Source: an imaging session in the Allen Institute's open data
# Inhibition in front of a still picture: climbing cells, unequal runs and surges in mouse visual cortex

A mouse runs on a disc and faces a pattern of stripes that does not move. Most of the inhibitory neurons in its primary visual cortex hold steady or fade. About one in twenty does the opposite. Some five seconds after the stripes last changed, these cells begin to climb, and they tend to keep climbing until the next change knocks them down. When the mouse stands still and does nothing, they hardly climb at all.

They are the most striking case of something seen throughout this hour of recording: what an interneuron does with a picture depends on the state of the animal. Two long runs at the same speed left the population at very different levels, and in the standing mouse an unprompted lick came with a larger surge than a change of the whole screen. Beneath these swings, the same cells kept a precise and unfading record of which stripes were on display.

## The circuit and the experiment

Cortical inhibition comes from a few families of cells. Parvalbumin (PV) cells restrain the cell bodies of excitatory neurons, and somatostatin (SST) cells restrain their dendrites. VIP cells mainly inhibit SST cells, which inhibit them in return. Layer 1, at the surface, has interneurons of its own. In this adult female mouse all the families carried the calcium indicator jGCaMP8s, so any assignment of a cell to a family below is a guess.

Two-photon imaging followed eight planes, from 40 to 324 µm deep, about 9.5 times a second. The results concern 419 cell bodies, leaving out those seen twice, near the image edge or unstable in brightness. Activity is given as a percentage of each cell's average fluorescence, after correction for the surrounding mesh of processes, the neuropil. In the figures, shading shows standard errors and horizontal bars span the middle half of the cells.

The mouse was in the first stage of learning to report visual change. A static grating stayed on the screen continuously and turned by 90° at random times, 306 times in all, typically 9 seconds apart. A lick within a second earned water, a premature lick postponed the turn, and 19 turns came with free water. On 50 sham turns nothing changed. The gratings were set at 0° and 180°, taken here to be vertical, and at 90° and 270°, taken to be horizontal.

The mouse worked in spells. Standing and licking, in minutes 0–12 and 19–34, it caught 79 of 100 turns and licked at 4 of 16 shams. During two runs of about seven minutes each it caught 2 of 77. It still noticed the turns: on those it ran through without licking, it slowed on average from 16 to 11 cm/s.

## A few cells climb until the picture changes

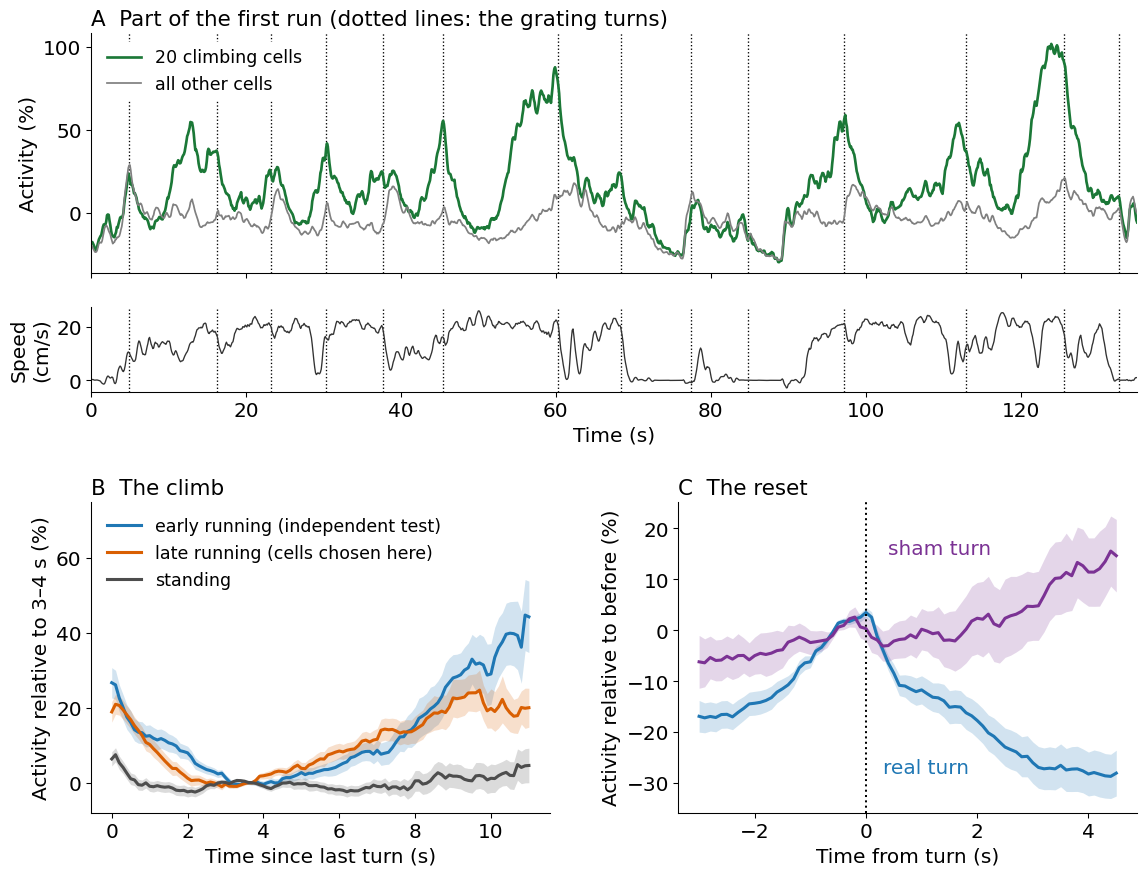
Twenty cells, lying from 81 to 324 µm deep, rose reliably between turns during running late in the session. The running earlier in the session gives an independent test (the top trace is an especially clear stretch). There, 19 of the 20 climbed too, gaining 27 ± 5% between a low point 3–4 seconds after one turn and the last second before the next. The other cells lost 2%, and the neuropil around the climbers stayed flat. Longer waits brought higher climbs (rank correlation 0.55). The group has no sharp boundary: choosing cells from the early running instead gives 45, which climbed by a more modest 8% in the late running.

A real turn ended the climb, and the 20 cells fell by 25% within three seconds. After the 11 sham turns during running they did not fall on average (+6%). When the mouse stood without licking, the climb shrank to 3 ± 2%. Yet the cells were not just following speed, for they gained the same 27% in the eight intervals in which the mouse did not speed up.

In trained mice, VIP cells ramp up in the brief gaps between familiar flashed images and are suppressed when the next image arrives (Garrett et al., 2020, eLife). The climbers resemble those cells, but they work over roughly ten seconds, with no gap in the stimulus and in the first stage of training.

Turns were never less than 6.8 seconds apart, so the climb began shortly before another became possible and could reflect expectation. But other work finds cortical ramps in naive mice and attributes them to recovery from the previous stimulus (Huang et al., 2026, Science Advances). A plausible mechanism here is that running supplies a steady excitation, each turn recruits inhibition that masks it, and the cells escape as that inhibition wanes. Whether the picture matters is unsettled. In early running the climb reached 40% under vertical stripes and 15% under horizontal ones, but the vertical waits happened to be longer, and in late running the gap was within chance (21% against 14%). If the climbers are VIP cells, they would gradually free excitatory dendrites from inhibition the longer nothing happens.

## Two runs at one speed hold the interneurons at different levels

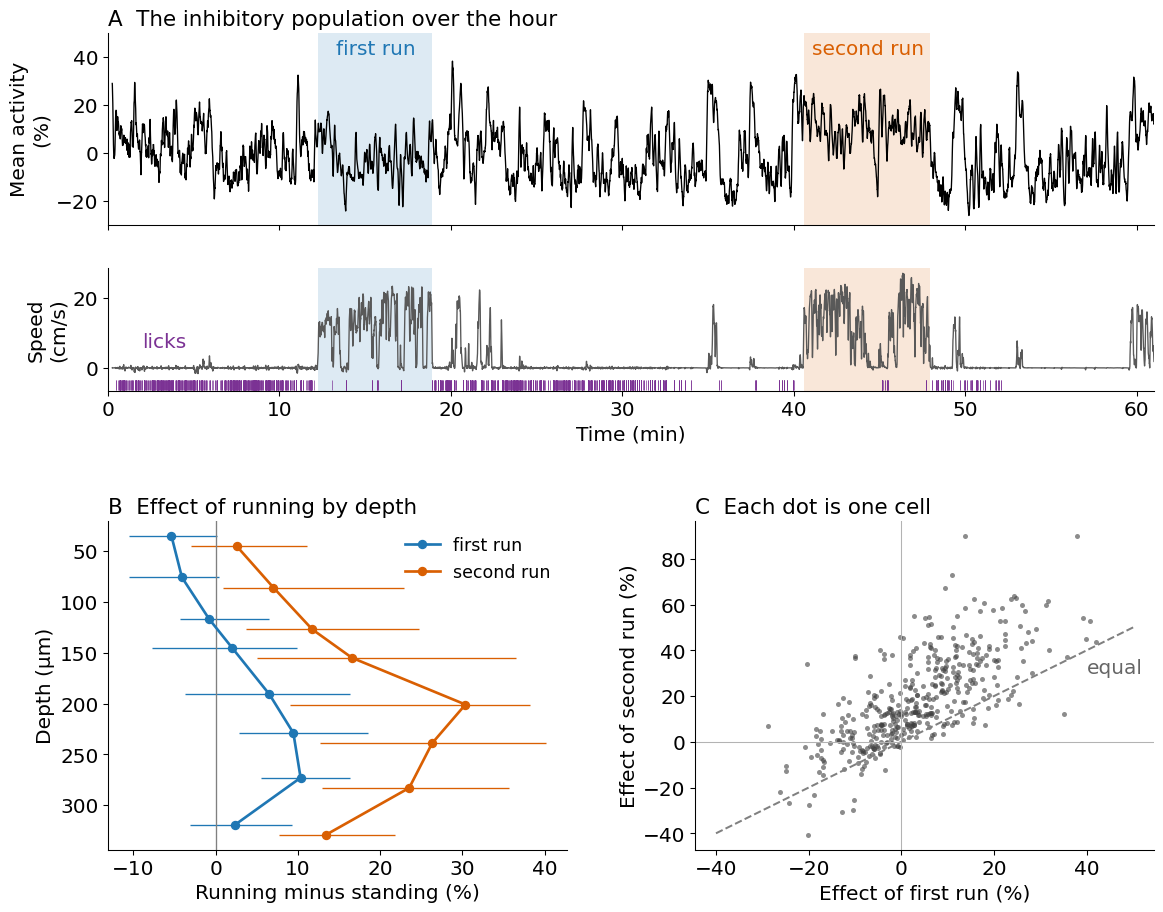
Running is known to raise the activity of VIP, SST and PV cells during visual stimulation (Pakan et al., 2016, eLife). Here the level they reached differed within the hour. The first long run, at 15 cm/s, held the median cell 3% above nearby periods of standing. The second, at 16 cm/s, held it 15% above. The share of cells gaining more than 10% went from 28% to 63%, and the share losing more than 10% went from 14% to 4%.

The difference seems to lie in the background on which running acted. When the mouse paused within the first run, the median cell dropped by 14%, no less than the 10% it dropped in pauses within the second, although all these pauses total little more than a minute.

The cells largely kept their order. Those most favoured by one run were most favoured by the other (correlation 0.72), while nine in ten shifted upward. Depth mattered both times. Cells below 200 µm gained a median 8.5% in the first run and 20% in the second, with less in the deepest plane. Cells in the top 100 µm, roughly layer 1, lost 4.5% and gained 4.6%. Their loss need not mean that running suppressed them, for it all but vanished against standing that was free of licks.

Slow drift of the tissue does not account for the contrast between runs. The 153 cells with the steadiest baselines showed it too, 3% against 13%, and short runs just after the first long one already reached the high level. About a quarter of the difference arose because the standing baseline was lower later on, when the mouse had mostly stopped licking. Changes in blood volume, which also alter fluorescence (Yogesh et al., 2025, eLife), may contribute.

The high state did not even need sustained locomotion. It switched on about 40 seconds before the second run, while the mouse only shuffled, at under 1 cm/s on average. The population then stood 29% above rest, higher than the 19% of the run itself, with a similar pattern across cells (correlation 0.76). Within both runs, faster running went with less activity.

The likely driver is an arousal signal that accompanies running only loosely. Cholinergic axons in cortex stay active through the long pupil dilations that go with locomotion (Reimer et al., 2016, Nature Communications), and interneuron subtypes differ systematically in how brain state affects them (Bugeon et al., 2022, Nature). A fixed sensitivity in each cell, combined with a varying supply, would preserve the order of the cells and shift their level. No pupil measurement was available to test this.

## A turn of the grating strikes hardest in the deepest cells

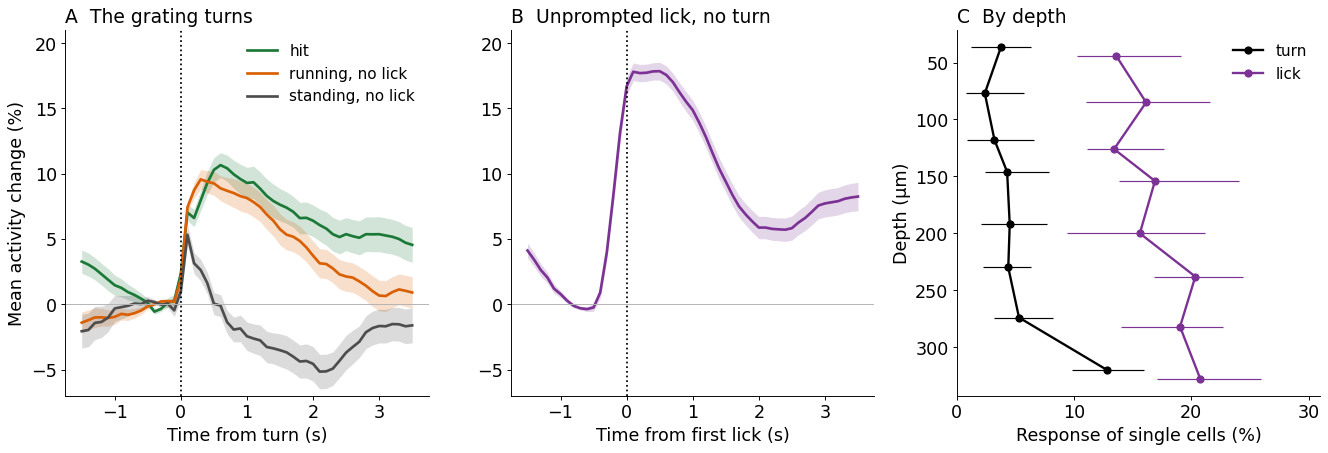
The population answered a turn within about 0.1 seconds. In all, 84% of cells rose and 3% fell. The response was similar through the upper seven planes, with a median of 4%, and then tripled to 13% at 324 µm, where all 53 cells responded. The weak upper responses are hard to separate from the neuropil. Under a harsher correction, 53% of all cells still responded, including 81% of the deepest.

The deepest plane lies near the top of layer 4, the main target of the visual thalamus. Its cells probably include PV cells that relay thalamic input as fast inhibition. The step is unlikely to be an optical effect of depth, since the lick response described below showed no such jump.

State governed how long the response lasted. In the standing, unresponsive mouse it was over in half a second and gave way to a dip. In the running mouse it lasted two to three seconds. Even its first moment was a little larger on hits than on standing misses, 7% against 5%, though the misses came mostly later, when the mouse had stopped working.

The response did not wear out over the hour. It averaged 6.5%, 5.3% and 7.5% in successive thirds of the session. It doubled from early to late running, from 5.5% to 10.8%, so the state that raised the cells' level also seems to have raised their gain.

## In the standing mouse, an unprompted lick outweighs the stimulus

On 164 occasions the standing mouse began to lick with no turn to prompt it and no water to collect. All but one of the 419 cells rose. The surge began about 0.4 seconds before the tongue reached the spout and averaged 18% from the lull that preceded it, or 13% from a longer baseline. Randomly shifted times gave at most about 2%. A rewarded hit, which combines a turn, licking and water, peaked at 11% when timed from the turn and 13% when timed from the lick. In 93% of cells the rise from the lull exceeded the average response to a turn, although turns during late running came close, peaking at 13%.

Movement of the brain should brighten some cells and dim others, and this surge had one sign. Its size was unrelated to how much the disc shook, and 87% of cells kept it under the harsher neuropil correction. Eye movements may contribute a little. A sideways glance sweeps vertical stripes across the retina, and the surge was slightly larger under vertical than horizontal stripes, 19% against 16%.

Because the surge precedes contact and needs no water, it cannot be a response to reward. More probably it is a brief burst of arousal or motor-related input that reaches the whole local circuit as the animal decides to act. The interneurons may receive it directly, or echo excitatory neighbours that were not imaged.

## The resting circuit surges too

Similar surges came when the mouse neither licked nor walked. In about eight minutes of such stillness, away from turns, rises of at least 10% in half a second occurred 12 times a minute, irregularly, and averaged 15%. The cells that rose most were those that rose most at licks (correlation 0.68). The resemblance to the response to a turn was much weaker (0.25). Spontaneous activity here looked more like the prelude to an action than a replay of vision. About a quarter of the surges came with a faint twitch of the disc, and whisking would have gone undetected, so many may accompany small movements.

These shared swings bound the cells together. In the standing mouse, the second-to-second activity of an average pair correlated at 0.39. Running halved this, to 0.19 in the first run and 0.18 in the second. The harsher neuropil correction halves all three values and keeps the contrast. The two runs thus loosened synchrony equally, although they held the cells at different levels.

The gratings were absent for only 20 seconds at each end of the session, but those glimpses agree. Pairs correlated at 0.42 at the start, with the mouse standing, and at 0.15 at the end, with it mostly running. The synchrony therefore appears to belong to the animal's state and not to the picture. Intermittent bursts of a common input during rest, giving way to steadier input during running, would produce it.

## Interneurons tell apart two gratings of the same orientation

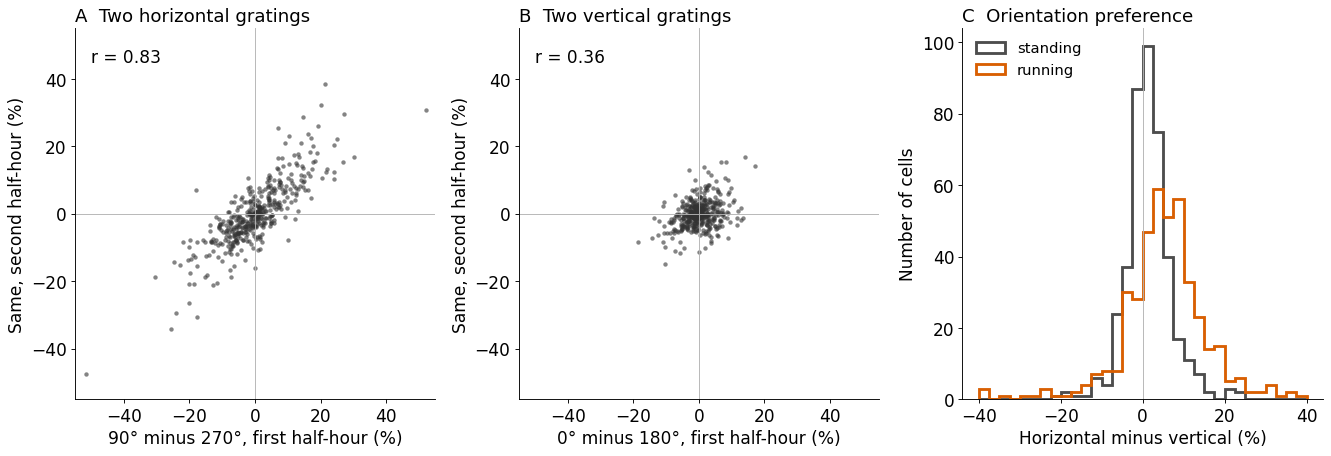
Although the response to a turn was brief, the pattern across cells persisted. At 3–6.5 seconds it identified the orientation after all 306 turns, on trials held out from fitting. At 14–15 seconds it was still correct for practically all of the 67 gratings that lasted so long, and it had not weakened. Over seconds, the common burst adapted away and the differences between cells remained.

Those differences went beyond orientation. A grating at 90° and one at 270° have the same orientation and should differ only in where the light and dark bars fall. Yet 62% of cells distinguished them, once state and the shared signal were allowed for. That is at least as many as distinguished horizontal from vertical (53%). Preferences held from the first half-hour to the second (correlation 0.83). Neighbouring cells had unrelated preferences, and the spread of preferences was over five times wider in cell bodies than in neuropil, which argues against stray screen light.

Interneurons are often described as pooling their neighbours indiscriminately. These cells apparently sample their inputs unevenly enough to retain a bias for bar position, and to express it for seconds.

The two vertical gratings were far less distinct. Only 10% of cells told them apart, with weak agreement between half-hours (0.36). In the first 0.3 seconds after a turn, the population identified which horizontal grating had appeared on 94% of trials, but which vertical one on just 52%, no better than chance. Given several seconds, it reached 100% and 88%.

Eye movements offer an explanation. Head-fixed mice shift their gaze mainly sideways (Meyer et al., 2020, Current Biology), which displaces vertical bars on the retina and leaves horizontal bars in place. Against this, responses to vertical gratings were no more variable from trial to trial. The two vertical patterns may simply have been more alike on the patch of screen these cells saw.

## More cells favour horizontal stripes, and running strengthens preferences

In the standing mouse, 88 cells held a higher level under horizontal stripes and 31 under vertical. During running the split was 172 against 32, and preferences spread almost twice as widely (a standard deviation of 10% against 6%). They matched between early and late running (correlation 0.79). The population as a whole was more active under horizontal stripes by 1.4 ± 1.3% when standing and 5.1 ± 1.5% when running, but the difference between those two is within chance. The mouse also ran more slowly in front of horizontal stripes. These figures allow for speed, but an accompanying difference in arousal remains possible.

The 32 cells that preferred vertical stripes during running answered a turn to vertical more than twice as strongly as the rest, 14% against 6%, and a turn to horizontal about equally. When the last grating, a horizontal one, vanished, most of them fell further, while about a quarter of the whole population rose by more than 15%. That happened only once, so it is a hint and no more.

The hint fits a known antagonism. Running enhances SST responses to large stimuli (Dipoppa et al., 2018, Neuron), whereas VIP cells favour weak stimuli and are suppressed by strong ones (Millman et al., 2020, eLife). One guess is that a small SST-like group, driven here by vertical stripes, holds down many other interneurons, which then appear to prefer horizontal. It does not explain everything: the climbing cells rose at least as much under vertical stripes, just when that group should have restrained them.

## What this hour shows

In this mouse, inhibition worked on several timescales at once. A turn produced a burst within a tenth of a second, strongest near layer 4. Surges lasting a second or two accompanied licks and punctuated rest. During running, a small group of cells tracked, over about ten seconds, how long the scene had been unchanged. A state lasting minutes set the overall level, and running speed was a poor guide to it.

All of this comes from one animal on one day, and the contrast between runs rests on two episodes. Whether the climbers are VIP cells, and whether their climb is learned or is there from the first exposure, are the clearest questions the session leaves open.

